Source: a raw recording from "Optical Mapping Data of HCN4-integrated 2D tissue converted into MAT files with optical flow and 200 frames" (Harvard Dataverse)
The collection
25 high-speed optical mapping recordings of cultured 2D cardiac tissue described as HCN4-integrated (HCN4 is a pacemaker channel), stored with optical-flow variables that are not shown here. The project README lists neonatal rat ventricular cardiomyocytes and calcium imaging; both are inferred to apply. Most recordings sharing a file-name code appear to be repeats of one tissue; this one has code 1, undocumented, perhaps dish or camera position.
What is shown: one grey-level panel of the authors' normalised signal; brighter means higher intracellular calcium (inferred). It shows change over time, not anatomy or single cells. A 3 x 3 pixel spatial filter is listed. The baseline was removed, apparently by a temporal high-pass filter, so darkening after a bright phase and slow recovery can be filter effects; dark grey can be resting tissue or no tissue. 300 frames, each the mean of 2 stored frames (201-800 of 4000); 164 x 164 pixels enlarged 2x; fixed contrast -0.4 to 1.0. Frame rate, times, pixel size, indicator, HCN4 cell location and any pacing or drug are unknown. The excerpt was not chosen for its content and may be uneventful.
Question for this movie: where and when does the calcium signal change across the field, and does any pattern repeat?

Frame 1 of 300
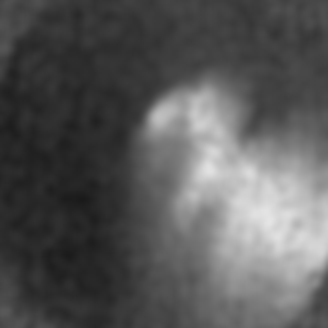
The sheet is a cultured layer of heart muscle cells, probably neonatal rat ventricular myocytes, caught with one part active and the rest quiet. In such cells, depolarisation opens L-type calcium channels, the entering calcium releases more from the sarcoplasmic reticulum, and SERCA and the sodium-calcium exchanger then clear it. Gap junctions pass the excitation on, so calcium normally rises as a travelling wave trailed by refractory tissue. HCN4 carries the inward "funny" current that helps pacemaker cells depolarise spontaneously; adding it may create sites that start beats, though where it sits here is unknown. The recording can test where activity arises, how it travels and whether it repeats.

Calcium is now high across a broad region that narrows into a curved arm with a hooked end. The arm partly encloses cells at an intermediate level, either just starting to rise or already recovering. The hook's crisp outer border could be an advancing front, but a single frame gives no direction. The shape would suit a rotating wave, or equally a front bending around slowly conducting, refractory or unexcitable tissue. The darkest flank may be resting or recently active cells, since the baseline filter can push signal below rest after a transient, or it may lack tissue.

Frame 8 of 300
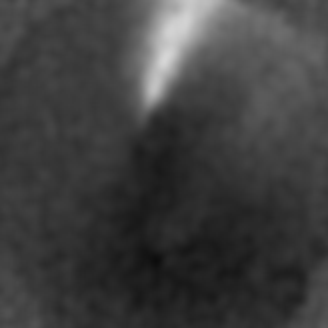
The excitation wave sweeps around an inner end that stays nearly in place, so the sheet now looks more like a rotating wave than a simple passing front. Cells above the hook activate first, and the notch between the hook and the broad active region fills in as the two fronts merge. Activity then reaches a sharp oblique limit at the far side, probably the tissue edge, and survives as a narrow band tapering to a free end near the old hook.

Calcium falls across the formerly active region, as expected from SERCA and sodium-calcium exchange, while its drop below rest may be filter undershoot. The band's leading side creeps toward the quiet flank more slowly than the earlier sweep. Incomplete recovery of sodium channels, weak coupling or strong front curvature could slow it. That flank has lightened, suggesting its earlier darkness was partly post-transient undershoot. A full turn is not yet shown, so a front pivoting around a block remains possible.

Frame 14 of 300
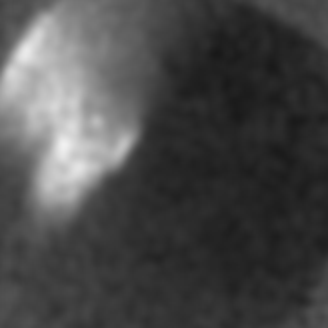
The wave has now invaded the flank that was quiet, so that flank is excitable tissue that had been resting, not bare dish. The narrow band widens into it, slowly at first and then faster. It reaches a crisp curved limit that is probably the culture's edge, while its free end extends down the same side, continuing the earlier sense of rotation. Cells first excited in the band are already losing calcium.

The wave's inner border stays sharp against cells whose calcium has only recently fallen, and excitation slides along its upper part without crossing. Cells that are still refractory would do this, as would poor coupling along that line. The inner end therefore travels along a line of block, correcting my earlier view that it stays nearly in place. A ragged, notched front suggests uneven coupling or recovery. A small spot outshines its neighbours; it peaks higher but falls to half of its own peak about as fast as they do, so these cells probably give a larger local signal and do not clear calcium more slowly. Re-entry still needs a completed turn.

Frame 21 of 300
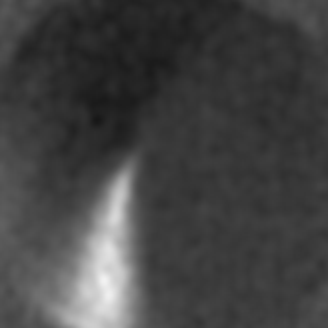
The wave now turns anticlockwise as displayed, around an inner end near the field's centre. Its outer part runs quickly down the flank to the curved limit, probably the culture's edge, then the front swings more slowly inward across cells that were quiet beyond the lower part of the oblique border. Conduction there was slow, not blocked. Along the upper part, excitation does not get through: the active strip dies out against cells that stay quiet, as expected where tissue is still refractory or poorly coupled.

The inner end slides along this line toward its lower end, by about a tenth of the field's width, so the wave rounds the blocked stretch without breaking through it. Calcium has fallen across the flank and upper region, leaving a narrow active wedge. Slow conduction would shorten the active zone this way. The far side is lightening as its post-transient undershoot fades, and is probably regaining excitability ahead of the front. Re-entry looks more likely, but the loop is not yet closed.

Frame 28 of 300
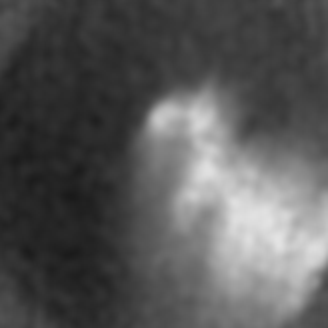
The wave has rounded the lower part of the sheet and is climbing the opposite side, so re-entry around a shifting inner end is now the best reading. Its outer part ran ahead along the culture's probable edge, while a separate finger rose near the centre. The wedge of quiet cells between them was then excited from its closed end outward, so conduction there was delayed rather than blocked. Uneven coupling or recovery would split a front this way.

The inner end has become a hook whose flank facing the recently active cells barely advances, probably because they are still refractory. Cells within its curve were bright moments ago and are now losing calcium, which favours recovery for the similar intermediate zone in the first frame. A second tiny bright spot, on the lower sheet and separate from the flank spot, stands out as its surround fades. It starts from a higher peak and falls in proportion, so it too is probably a patch with a larger signal. The broad region and hooked arm resemble the opening pattern, suggesting a nearly completed turn; whether the period holds needs further turns.

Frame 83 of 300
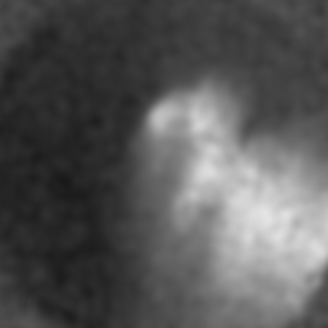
The loop has now closed: the calcium wave circulates as sustained re-entry, each turn re-exciting cells that recovered while it was elsewhere. Over the latest full turn, activity climbs from the hook, crosses the upper sheet, descends the flank, rounds the bottom and returns, with no separate focus needed to restart it. Similar patterns recur near frames 1, 28, 56 and 83, giving a period of about 27-28 frames.

The hook, the notch and the split into a central finger and outer front all return in nearly the same places, and the small bright spot on the lower sheet flares again. Lasting differences in coupling, fibre direction or excitability could hold the inner end there. A stable rotor in fairly uniform tissue would also repeat itself, because each turn lays down the refractory pattern that steers the next, so fidelity alone does not show anchoring. The matched turns show no obvious calcium alternans, so cells probably recover enough between visits. HCN4 might have helped trigger re-entry, but its role remains untested here.

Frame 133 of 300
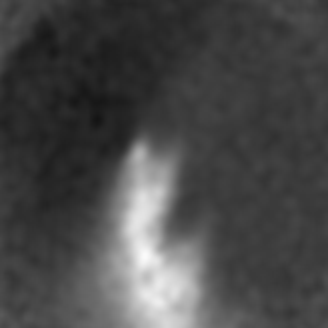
The re-entrant wave persists unchanged: the same circuit is being re-excited, with no sign of breakup, drift or a competing focus. In the latest turn, the twin-fingered front of frame 106 returns almost exactly by frame 133, so the period is still about 27 frames. Calcium brightness also matches, which again argues against obvious alternans.

Conduction varies with direction in a repeatable way. Activity sweeps quickly up one side and down the other, but narrows to a slow-moving band as it swings across the upper sheet and then the bottom. Cells aligned along the fast axis could explain this, since in aligned myocyte cultures gap junctions favour end-to-end spread, though alignment is not visible here. The inner tip shuttles along a short line, probably a zone of block. Tissue ahead has lightened back to rest before each arrival, so it is probably excitable again, which would help keep the circuit stable.

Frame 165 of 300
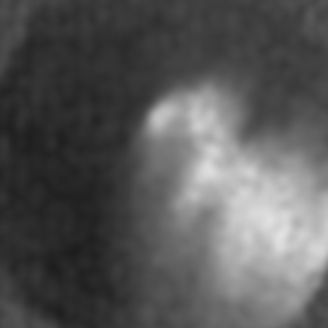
The re-entrant circuit is unchanged after slightly more than one further turn. The twin-fingered front of frame 133 returns at frame 160, and the hook of frame 138 returns at frame 165 with its inner end in almost the same place. If the opening hook marks the same phase, the sheet has completed about six turns at roughly 27 frames each. Such regularity suggests that conduction speed and path length are steady, and the inner end shows no progressive drift.

Each active band has a steep leading side and a graded wake, consistent with rapid, triggered calcium release followed by slower removal through SERCA and sodium-calcium exchange. Cells inside the hook retain fading calcium from their recent activation, so the pivot is probably bordered by working cells rather than a large inert hole. No independent focus appears. Any HCN4 pacemaker cells in the circuit may be reset by each passing wave before they can fire, but this recording cannot test that.

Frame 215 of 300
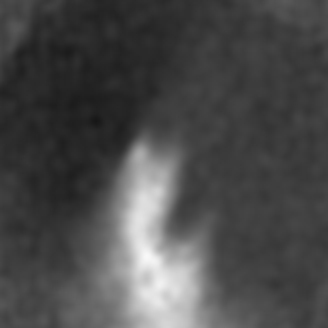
The sheet remains locked into the same re-entrant circuit. Just under two turns have passed since the hook at frame 165, and the twin-fingered front returns at frames 188 and 215 with its notch and inner tip almost unchanged. Together with its earlier appearances at frames 106, 133 and 160, this gives a period of about 27.3 frames, with no obvious speeding, slowing or drift.

Cells on the lower flank are quiet at frame 201, active at 205-208, fading by 212 and low again at 215. At any one place the signal stays above half its height for only about 4 frames, and is clearly raised for about 7, roughly a quarter of each turn. That probably leaves an excitable gap of recovered tissue ahead of the front, which would help explain the stability, although calcium does not directly measure membrane refractoriness and the filter may shorten the apparent decay. The small bright flank spot reappears at frame 205, at the same phase as in frame 14, favouring a fixed local feature over chance. No other focus appears.

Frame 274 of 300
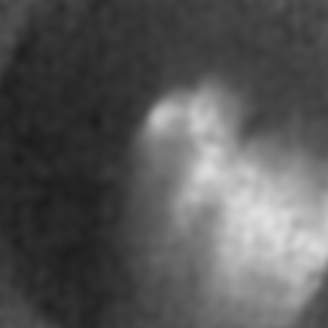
The sheet remains captured by one re-entrant wave. Just over two turns separate this frame from frame 215, and the hook, notch and bright broad front of frame 247 return 27 frames later almost unchanged. If the opening hook marks the same phase, about ten turns have passed at roughly 27.3 frames each. The path shows no net drift. Calcium peaks have slipped by about 5% since the start, too gently and evenly to look like alternans or failing cells; slow dye loss or signal processing could explain it.

The latest turn shows how the pivot works. At frame 257, excitation stops along an oblique inner line, leaving cells beyond it quiet. At 261-267 the wave rounds the line's lower end as a narrow, slow band; by 271-274 it sweeps rapidly back up the far side across recovered tissue. Cells facing each other across the line fire about half a turn apart, and cells on it show a small rise for each passage, so the wave runs around this line without crossing it. A short zone of functional block fits better than a large inert hole, though weak coupling could contribute. No independent focus appears, so re-entry alone can account for the rhythm, and HCN4's contribution stays unresolved.

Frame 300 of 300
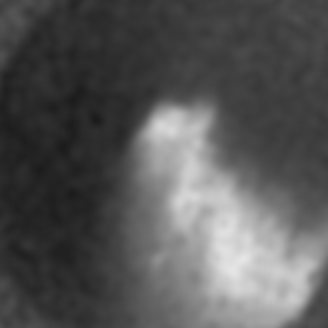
The sheet ends still captured by the same re-entrant wave, just short of completing an eleventh turn if the opening hook marks the start. Only 26 frames separate this hook from the last, and the upper arm and outer front are correspondingly less advanced, as a steady period near 27.3 frames predicts. The order also repeats: activity crosses the upper sheet by 278-283, fills the flank by 287, narrows as it rounds the bottom at 291, and climbs again by 296-300 with its outer edge running ahead.

The small flank spot matches its neighbours before the wave arrives (278-283), outshines them at 287 and is darker at 296-300. Its signal rises and falls on the same time course as its surround but about a third larger, with a deeper filter undershoot, so a larger transient, more cells or more dye there fits better than slow clearance. It follows the passing wave and does not precede it, so it is not acting as a pacemaker. Every visible beat is explained by circulation around a short, probably functional line of block, leaving HCN4's role unresolved.

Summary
The sheet behaves as a cultured heart-muscle layer captured by one rotating wave. Each activated cell excites its neighbours, presumably through gap junctions, and its calcium rises steeply and then falls as SERCA and sodium-calcium exchange are expected to clear it. The wave travels anticlockwise as displayed. From the hooked pattern of frame 1 it crosses the upper sheet (frame 8), descends the opposite flank (14), swings as a narrow wedge around the bottom (21) and climbs again by 28. Because the cells ahead have recovered, the wave keeps re-entering its own path. The hook recurs at frame 83 and again near 274, so about ten turns are completed, with the eleventh nearly finished at 300. The inner end shuttles along a short oblique line near the centre, about a fifth of the field long, without net drift. The wave runs around this line and not through it. Period stays within about 0.5%; calcium peaks fall by about 5% over the movie, with no breakup, alternans or separate focus visible. How the rotation began, and whether HCN4 contributed, cannot be determined. Neonatal rat myocyte sheets without added HCN4 can also enter spontaneous, steady re-entry [PMC4452796].

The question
The movie answers this clearly in frame counts and relative position, but not in seconds, distances or cell types. Calcium rises in sequence around a central pivot: one side, upper sheet, opposite flank, bottom, then back (frames 1, 8, 14, 21, 28). The pattern repeats every 27.3 frames, or about 55 stored frames. The kymograph shows eleven evenly spaced activations below the pivot, near frames 24, 51, 79, 106, 133, 160, 188, 215, 242, 269 and 296. The matching hooks at 1 and 83 show that the spatial pattern repeats too; frame 300 is slightly earlier in the cycle. Dark phases partly reflect filtering, so recovery times are less certain than arrival times.

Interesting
1. The inner end returns to the same short line every turn, where the signal is weak and rises slightly twice per turn, once for each passage; blur between the two sides could add to this. In three other recordings of what looks like the same sheet, its bright spots stay put but the line lies elsewhere, at a similar slant. That favours functional block over a scar. The line also runs roughly along the axis of fastest conduction, about twice the slowest, as in re-entry shaped by cell alignment. I am confident of the stability, fairly confident that the line is not a fixed gap. Voltage mapping, then connexin and actin staining of the same dish, would test the alignment.

2. The climbing front splits each turn into a central finger and an outer part, leaving a notch that fills late (frame 215). The notch forms beside a patch of weaker calcium signal that the other recordings show in the same place, so slow conduction through sparse or poorly coupled cells is plausible. The recurrence is certain, the mechanism open. Pacing from several sides would show whether the delay depends on direction.

3. Part of the sampled line, about midway along it, peaks higher and then darkens more each turn (kymograph). It decays as fast as its surround, so it is probably a scaled-up signal and not slow clearance: larger transients, or denser cells or dye, with filtering deepening the trough. Its recurrence in the other recordings makes me fairly sure it is fixed to the tissue. Unfiltered ratiometric calcium imaging with cell-density and HCN4 staining could separate these.

